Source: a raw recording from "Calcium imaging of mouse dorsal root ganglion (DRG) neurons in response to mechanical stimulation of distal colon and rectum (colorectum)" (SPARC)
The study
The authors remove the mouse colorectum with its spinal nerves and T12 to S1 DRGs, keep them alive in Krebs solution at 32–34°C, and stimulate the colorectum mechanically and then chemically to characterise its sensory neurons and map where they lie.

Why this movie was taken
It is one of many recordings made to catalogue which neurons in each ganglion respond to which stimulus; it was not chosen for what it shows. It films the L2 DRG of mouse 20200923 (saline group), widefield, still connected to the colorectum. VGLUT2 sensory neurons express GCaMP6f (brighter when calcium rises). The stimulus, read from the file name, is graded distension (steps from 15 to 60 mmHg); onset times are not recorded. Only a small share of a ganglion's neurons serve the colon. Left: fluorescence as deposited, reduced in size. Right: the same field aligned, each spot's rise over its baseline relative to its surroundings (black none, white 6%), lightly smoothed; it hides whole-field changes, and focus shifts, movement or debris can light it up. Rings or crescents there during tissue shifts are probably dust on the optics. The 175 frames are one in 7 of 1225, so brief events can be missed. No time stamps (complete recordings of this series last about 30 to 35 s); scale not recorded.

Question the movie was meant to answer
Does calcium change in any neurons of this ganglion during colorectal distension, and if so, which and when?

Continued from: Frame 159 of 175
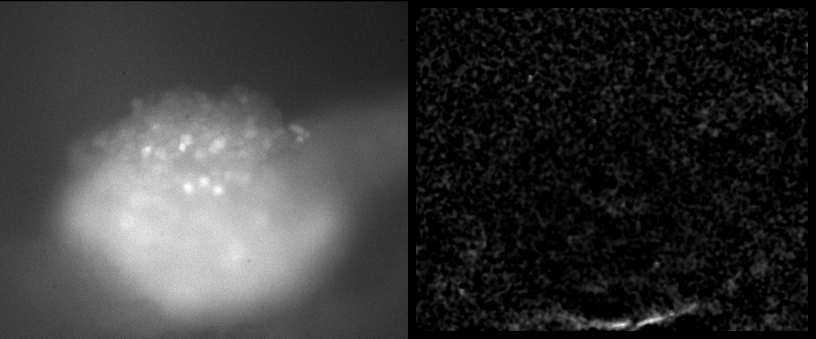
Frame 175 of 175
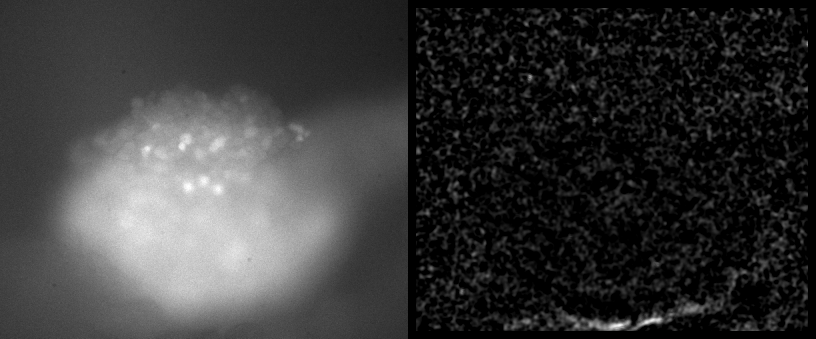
The ganglion stays at rest to the end of the recording, and no resolved sensory neuron raises its calcium. For about 3 s more, at the usual recording length, the far-margin streak holds nearly level, the side spur only fluctuates and no further jolt comes. The quiet since the fourth return is now about 8 s, longer than the roughly 6 s spacing of the jolts, which further favours a finite series over a continuing rhythm. The specks noted around the central row sink back into flicker, so they were not a delayed response. Stronger flicker in the last frame also covers areas without tissue, so it is noise rather than firing.

Overall, the movie identifies no distension-responsive neuron among the cells in focus. That fits the segment: tracing from the mouse distal colon labels mainly L6, with far fewer cells in S1 and T13 to L1 (PMC11263295). It does not show that L2 lacks colonic neurons: the blurred depth is untested, weak or brief firing could be missed, and no pressure trace confirms that the jolts were distensions.

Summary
DRG somata are fed by axons from the body. If colonic stretch makes an axon spike, the spikes can invade its soma, open calcium channels and brighten GCaMP6f. Here the ganglion moved, but its resolved neurons showed no convincing response. Four displacements ran over frames 9–32, 41–65, 74–97 and 106–130, about 2–6, 8–13, 15–19 and 21–26 s at roughly 0.2 s per frame. Each began abruptly, was held for 24 or 25 frames (about 5 s) and reversed. Measured from the starting position, they grew in the ratio 1 : 1.7 : 2.4 : 3.6, the largest being about one soma's width. In earlier work of this kind the colorectum was distended to 15, 30, 45 and 60 mmHg in 5 s steps (PMC6513768). The displacements therefore probably mark those four steps, although no pressure was recorded.

Three bright central somata and a dimmer neighbour rose slightly in every hold, reaching about 2% in the fourth, and fell as the tissue returned. At the same time they became sharper, while a small cap soma dimmed and blurred. The ganglion stayed near rest from frame 137 to 175.

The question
The movie answers this partly. No neuron in focus shows a calcium rise that can be confidently assigned to distension, at any of the four probable steps or after release. The only candidates are the three central somata and their dimmer neighbour. Their gain scales with the displacement, starts and ends with it, and stays below the quick 3% rise used to accept a response in earlier work (PMC6513768). In a second recording of this ganglion focused deeper, with similar timed shifts, the three bright somata dim and blur instead, so their gain is best explained by focus. The neighbour rises in both recordings; it still tracks position, but slight force-locked firing is least excluded there. Clear single-cell transients of 4 to 6% do appear in a T13 recording of the same series, so the method can show activity. The blurred depth is untested, so L2 may still contain responders, though tracing from the mouse distal colon labels mainly L6, with far fewer cells in S1 and T13 to L1 (PMC11263295).

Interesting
1. The displacements start 32 or 33 frames apart, last equally long and grow, so tissue movement probably reports the distension steps and could supply the missing stimulus times. I am fairly confident; pulsed flow remains possible. The ganglion moves mostly toward its cap, across the visible trunk, so the pull may arrive by another attachment. Recording pressure with the video, stopping perfusion, or slackening the nerve would test it.

2. The central row's graded signals look like a pressure-coded response, yet reverse with focal plane. The dimmer neighbour does not reverse and deserves a second look. A calcium-insensitive red marker, faster focal-stack imaging, and distension with conduction blocked by tetrodotoxin or lidocaine on the nerve would separate firing from focus. A rise that survives the block would point to local pull or focus.

3. About ten somata stay bright throughout. They may express more GCaMP6f, or hold high calcium because of injury or cell type. The brightness is certain, the cause unknown. Imaging a co-expressed reference protein, checking viability, and testing their response to high potassium would help.

